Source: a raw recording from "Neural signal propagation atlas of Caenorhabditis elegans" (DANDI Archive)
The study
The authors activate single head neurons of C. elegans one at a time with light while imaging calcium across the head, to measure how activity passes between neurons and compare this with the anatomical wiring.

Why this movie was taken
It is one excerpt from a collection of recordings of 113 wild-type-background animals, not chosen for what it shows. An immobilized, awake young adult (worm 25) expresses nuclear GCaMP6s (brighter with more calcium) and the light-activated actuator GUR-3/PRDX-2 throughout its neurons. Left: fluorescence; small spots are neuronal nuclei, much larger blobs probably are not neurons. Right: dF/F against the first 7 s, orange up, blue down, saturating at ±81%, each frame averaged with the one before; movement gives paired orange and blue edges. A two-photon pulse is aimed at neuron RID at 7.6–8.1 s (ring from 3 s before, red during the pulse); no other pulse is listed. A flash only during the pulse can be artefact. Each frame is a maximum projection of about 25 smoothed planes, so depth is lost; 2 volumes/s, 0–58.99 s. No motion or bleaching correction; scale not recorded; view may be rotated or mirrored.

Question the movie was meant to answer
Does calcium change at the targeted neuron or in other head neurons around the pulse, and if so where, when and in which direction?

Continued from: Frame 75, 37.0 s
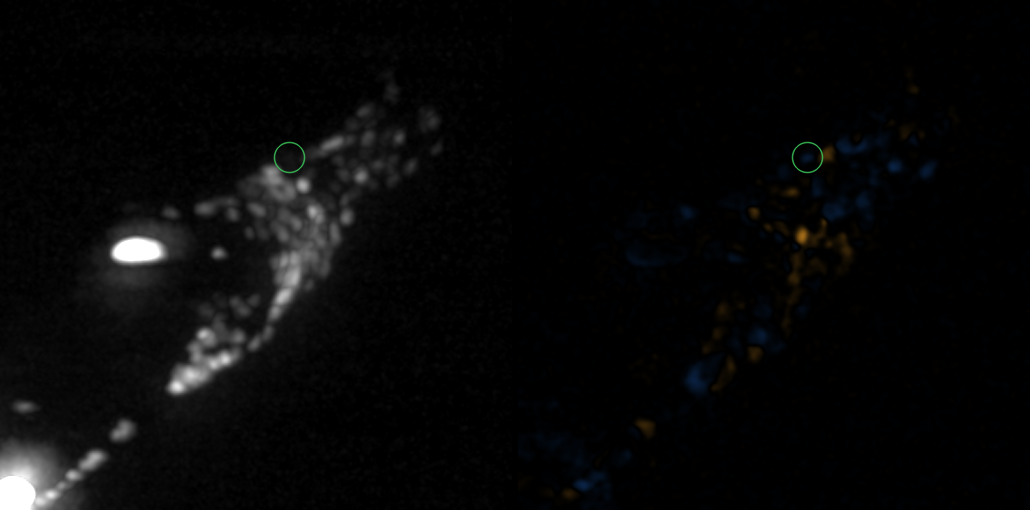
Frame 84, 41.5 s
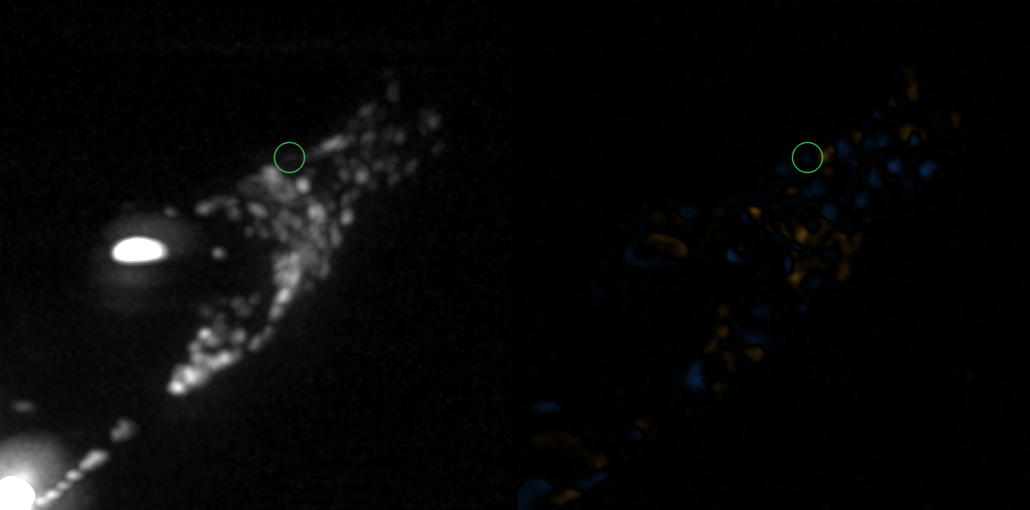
The deep nucleus below RID is close to the end of its long decline, at about one and a half times rest. Its dF/F weakens by 41 s and breaks into patches mixed with small decreases by 41.5 s. The slow decline fits repolarization followed by nuclear calcium clearance; the final break-up is abrupt and probably reflects displacement of these packed nuclei.

The two ventral neurons show no new sustained rise. Both weaken around 38.5 s, partly recover by 40–41 s and weaken again at 41.5 s. At both low points the bright, probably non-neuronal body gains an increase along one edge, and tissue beside the cord changes too. Small movement therefore explains these dips better than calcium cycling.

The tailward ventral-ganglion decrease persists but has shrunk, with that nucleus back to about three quarters of rest, and the bright nucleus dorsal of the deep one has recovered most of its loss. A nucleus on the ventral side near the nose instead keeps losing signal, as it has since about 15 s.

RID stays at about a third of its resting signal and its noseward neighbour is fainter, with no delayed activation evident.

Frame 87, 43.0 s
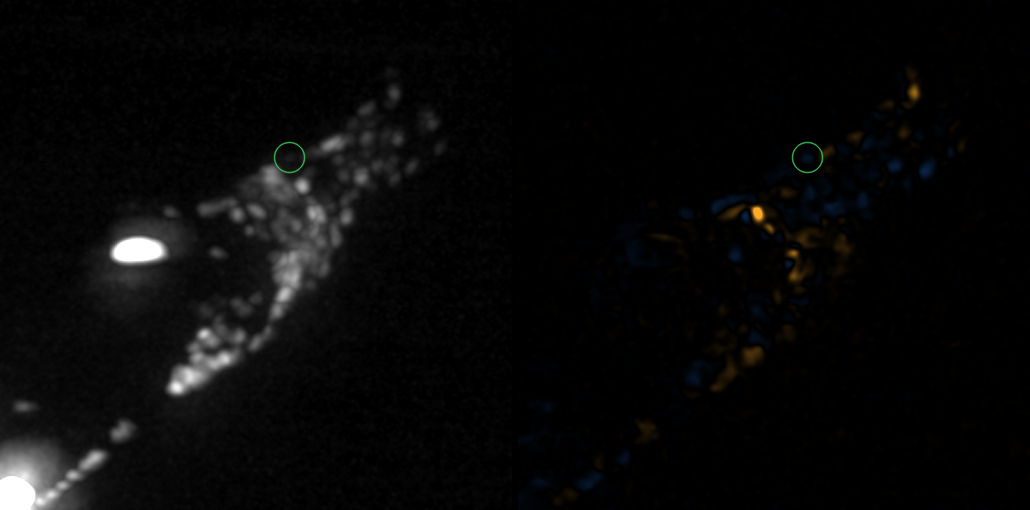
A nucleus in the ganglia tailward and ventral of RID brightens progressively from about 42 s, reaching near the top of the dF/F scale at 43.0 s. The climb over about a second fits calcium entry, but a small decrease lies against it and the elongated structure just tailward develops opposite-signed edges, so displacement probably contributes. Persistence would help separate these.

The two ventral neurons brighten again as the strong increase along the bright, probably non-neuronal body fades at 42 s. The nucleus at the start of the cord is restored by then and weakens slightly by 43 s, while the ventral ganglion nucleus strengthens through 42.5 s. This supports slight movement behind their last dip, rather than renewed calcium cycling.

The deep nucleus below RID shows no convincing recovery; its area holds curved, mixed-sign edges. A nucleus near the nose brightens at 43.0 s, too recent to interpret. RID stays at about a third of its resting signal above background, so nothing links these changes to its pulse 35 s earlier.

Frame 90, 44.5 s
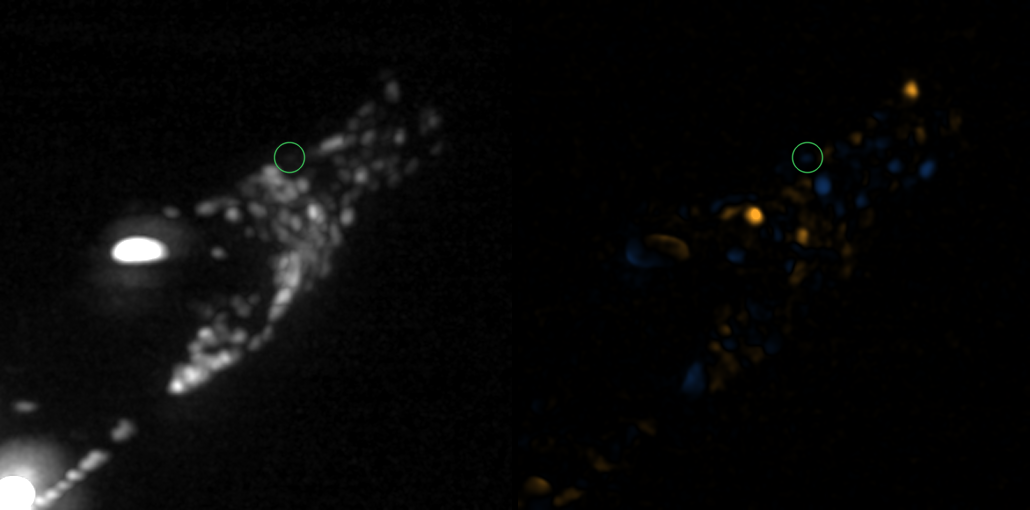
Two neurons probably have genuinely raised calcium, because both brightenings I left open at 43.0 s persist. The nucleus tailward and ventral of RID stays near or at the top of the dF/F scale and becomes rounder, while the decrease against it and the paired edges of the elongated structure fade. The nucleus near the nose also strengthens into a compact spot, to more than three times its resting fluorescence. Calcium entry now explains both better than displacement alone, but similar timing in two cells does not establish a connection.

The two ventral neurons weaken: the ventral ganglion nucleus breaks up by 44.0 s and the nucleus at the start of the cord fades gradually. Opposite edges sharpen on the bright, probably non-neuronal body, and the tailward ventral-ganglion decrease becomes compact, so a tissue shift probably contributes.

A nucleus just ventral and noseward of RID dims as a whole; it has flickered since before the pulse, so a shift is likelier than calcium loss. RID itself stays at about a third of its resting signal, with no sign of delayed activation.

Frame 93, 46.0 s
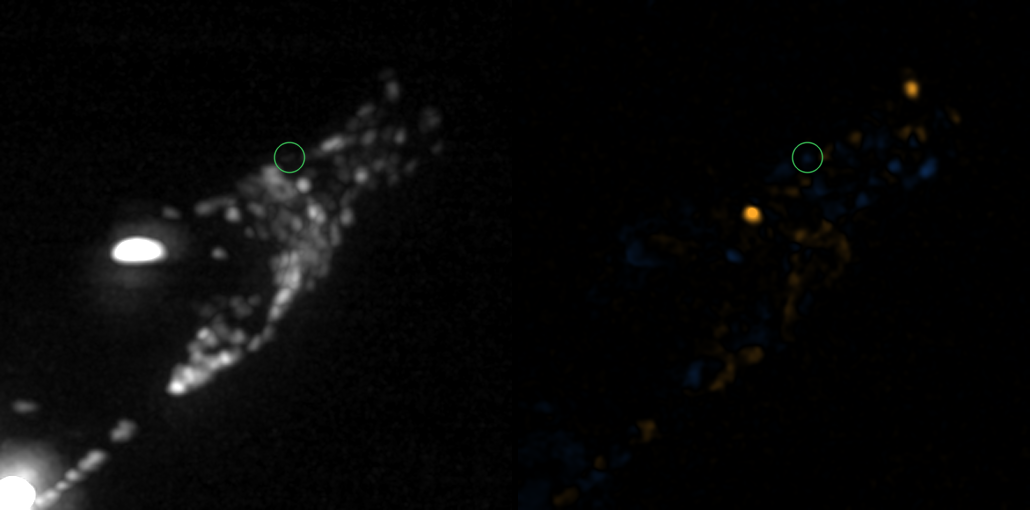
The nucleus tailward and ventral of RID holds its calcium high, staying at the top of the dF/F scale as a compact round spot for about three seconds after its climb. The paired edges that once surrounded it are mostly gone, so this cell is probably still depolarized or clearing calcium slowly. The nucleus near the nose also stays raised; the two still need not be connected.

Tissue is meanwhile settling back toward its baseline position, because the opposite edges on the bright, probably non-neuronal body fade by 46.0 s. Over the same interval the nucleus ventral and noseward of RID loses its decrease, so the dimming I noted at 44.5 s was more likely displacement than calcium loss. The start-of-cord nucleus regains a little, and the tailward ventral-ganglion decrease shrinks. Part of that shrinkage is resettling and part a slow recovery under way for many seconds.

The raised spot deep below RID fades, while thin curved strands around it suggest residual shift rather than recruitment. RID remains well below its resting signal.

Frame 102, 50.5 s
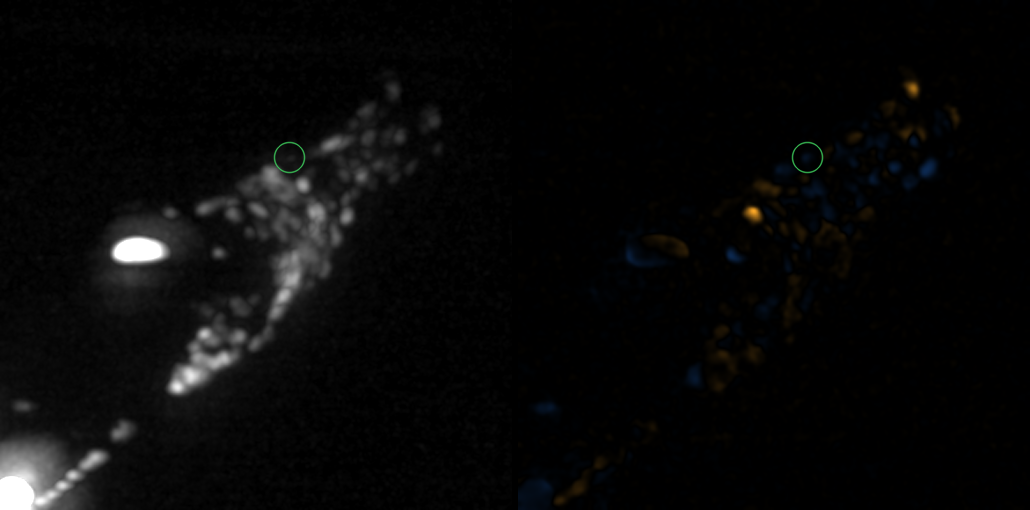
The nucleus tailward and ventral of RID is probably starting to clear its calcium. It stays near the top of the dF/F scale to about 49 s, then shrinks and weakens by 50.5 s, and it is also dimmer in the fluorescence. Holding for several seconds and then declining suits a neuron that was active and is now repolarizing. A patch on its dorsal side climbs steadily from about 47 s, to about one and a half times rest; so smooth a rise suggests calcium entering a neighbour, though a thin decrease along the first cell's edge shows some displacement. The nucleus near the nose remains raised, slightly weaker, while one on the ventral side near the nose has faded to about a third of rest.

The resettling I noted at 46.0 s did not last: opposite edges return on the bright, probably non-neuronal body by 47.5–48 s and sharpen at 50.5 s. The bright body beside the cord flips from above to below baseline. The start-of-cord nucleus falls almost to baseline, and the ventral ganglion breaks into patches, so movement may explain part of both losses.

RID remains well below its resting signal, with no delayed activation 42 s after its pulse.

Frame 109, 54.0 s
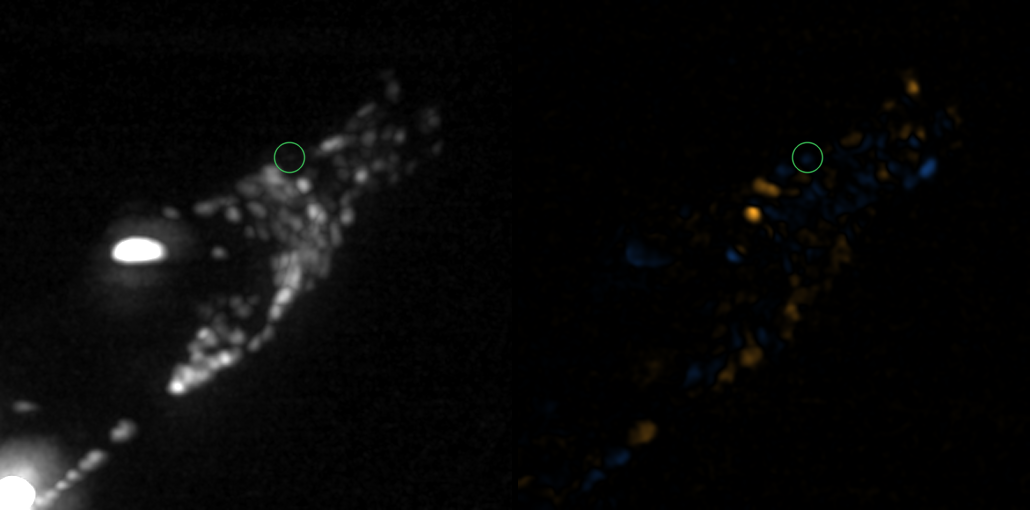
A neuron just dorsal of the nucleus tailward and ventral of RID goes through a calcium rise. It climbs smoothly to about twice its resting fluorescence at 52.5–53 s and is just past its peak at 54.0 s. The rise outlasts the tissue settling, so calcium entry explains it better than displacement. The nucleus beside it weakens to about 52 s and then strengthens again, but these swings match the general flicker; on average it holds at a little over twice rest after its earlier drop. The nucleus near the nose fades gradually, probably clearing calcium.

The head tissue settles back toward its baseline position, and the two ventral neurons regain their raised signal as it does. The opposite edges on the bright, probably non-neuronal body shrink by 53.5 s, and the body beside the cord loses its decrease. The start-of-cord nucleus, at or just below baseline to 51.5 s, recovers from 53 s, and the ventral ganglion nucleus becomes compact again by 54.0 s. This supports movement behind much of their last loss.

RID remains well below its resting signal, still without a delayed activation.

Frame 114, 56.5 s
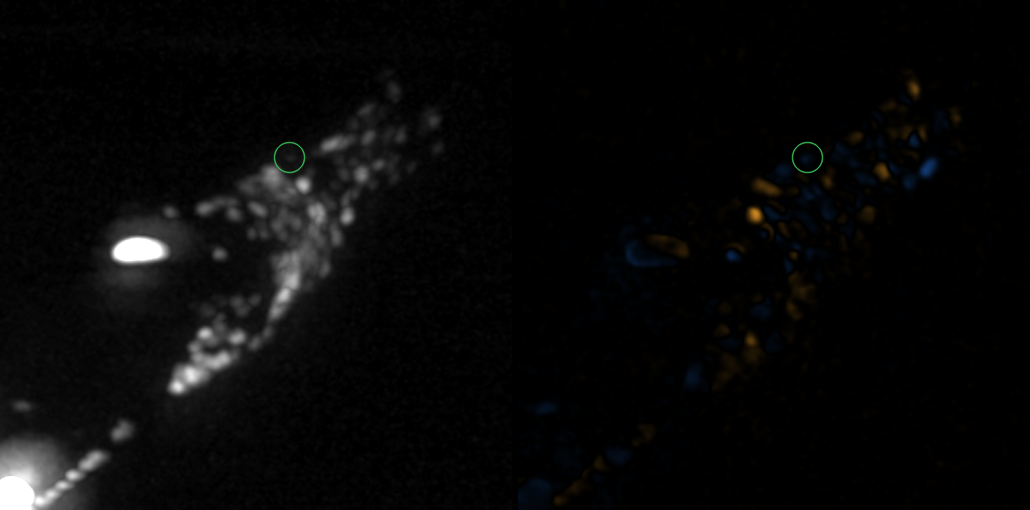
Small, repeated tissue movements account for most of the quick ventral change. The start-of-cord nucleus loses much of its raised signal by 55.0 s, partly regains it by 55.5–56.0 s and weakens again at 56.5 s, in step with the body beside the cord switching below, above and again below baseline. Such swings within half a second are too fast for nuclear GCaMP6s clearance, so its recovery at 54.0 s was probably displacement too. The ventral ganglion nucleus stays raised to 56.0 s, then breaks up as opposite edges return on the bright, probably non-neuronal body.

The nucleus tailward and ventral of RID stays raised through these swings, which supports sustained calcium there. Its dorsal neighbour is now declining from its 53 s peak, as a neuron clearing calcium would. A nucleus on the ventral side, noseward of RID, has brightened since about 53.5 s to some one and a half times rest; calcium entry is possible, but decreases around it also fit displacement.

RID remains well below its resting signal, without a delayed activation 48 s after its pulse.

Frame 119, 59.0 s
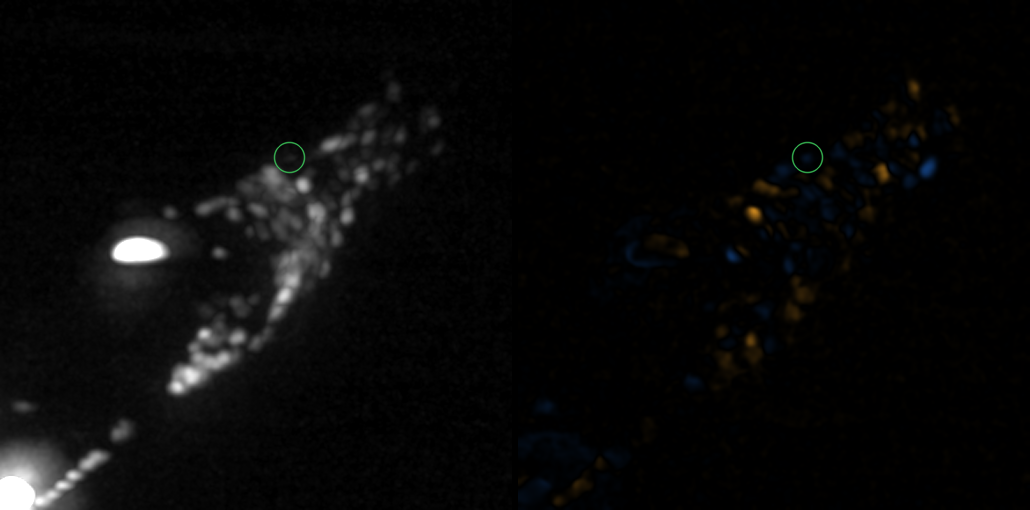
The head keeps making small movements as the recording ends. The start-of-cord nucleus brightens at 58–58.5 s and is nearly back to baseline at 59.0 s, too fast for nuclear GCaMP6s clearance, so displacement remains the best explanation.

The nucleus tailward and ventral of RID stays raised, at a little over twice rest, which still supports sustained calcium there. Its dorsal neighbour has decayed to about one and a half times rest, completing a rise and partial fall that look like one calcium transient. The nucleus noseward of RID on the ventral side is strongest at 58.5 s, but the dark edge against it leaves displacement possible. A nucleus on the ventral side near the nose ends at about a quarter of its starting signal, after a steady loss that bleaching, depth drift or falling calcium could each produce.

RID ends at about 40% of its resting signal above background. Over the whole movie it never rises after the laser flash; it dims within a second of the pulse and further as other neurons fall. The rises elsewhere, starting about five seconds after the pulse, fit a spontaneous state change at least as well as slow peptide signalling. With one pulse and a very dim target, a small RID response cannot be excluded.

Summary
Head neurons of *C. elegans* signal through synapses, gap junctions and diffusing neuropeptides. Here nuclear GCaMP6s reports their calcium, with a lag of up to seconds. The network stayed near baseline until the pulse at RID (7.6–8.1 s). A diffuse flash in the target at 8.0 s was probably laser light. RID then dimmed within a second, to just over half its resting signal above background, sank into background by about 20–27 s, and ended at about 40%.

From about 13 s two groups of neurons changed in opposite directions. A deep nucleus below RID, a spot just noseward of RID and two ventral nuclei brightened, the deep one about fourfold at 23 s, with a steep loss by 27.5 s that the saturated dF/F hides. A nucleus dorsal of the deep one, one at the tailward end of the ventral ganglion, a cord cell and several others faded to about 55–70%; most, though not all, had largely recovered by the mid-forties. From about 42 s a nucleus tailward of RID and one near the nose rose; a neighbour of the first followed, peaking near 53 s. Quick flicker shared by many nuclei ran through the whole recording, before the pulse too, and explains most half-second ventral swings.

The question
The movie answers this partly. The targeted neuron shows no rise beyond the flash, which also appears at targets in other recordings. It shows a lasting decrease (9.0, 20.0, 31.0 and 59.0 s). The immediate step could be indicator bleached by the pulse, lower calcium or displacement; the further fall and partial return coincide with the fading group.

Other neurons change in both directions: up in the deep nucleus and RID's noseward neighbour (18.0 and 23.0 s), down in the tailward ventral-ganglion nucleus and the nucleus dorsal of the deep one (20.0 and 27.5 s). These begin about five seconds after the pulse. With one pulse and no demonstrated RID activation they cannot be attributed to RID; spontaneous activity fits at least as well as slow peptide signalling.

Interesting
1. Two opposed groups change together between about 13 and 40 s. Long-lasting, anti-correlated activity of forward- and backward-related neurons such as RME and AVA is known from other recordings (PMC13661047), so this may be a switch of motor-command state in an animal that cannot move. I am fairly confident of the opposed changes, not of the identities. Naming the cells with a multicolour identity strain would test it.

2. RID fades with the falling group. In moving animals RID is active in forward movement and low in reversals (PMC5120884), so a reversal-like state could have silenced it. Confidence is low in so dim a nucleus. Repeated and sham pulses, a calcium-insensitive nuclear marker and animals lacking the actuator would separate calcium, bleaching and movement.

3. The active set turns over: the deep nucleus has nearly returned to rest when the tailward and near-nose nuclei rise together at about 42.5 s. I am fairly confident of those rises, but not of any connection. Longer unstimulated recordings would show whether the sequence recurs.

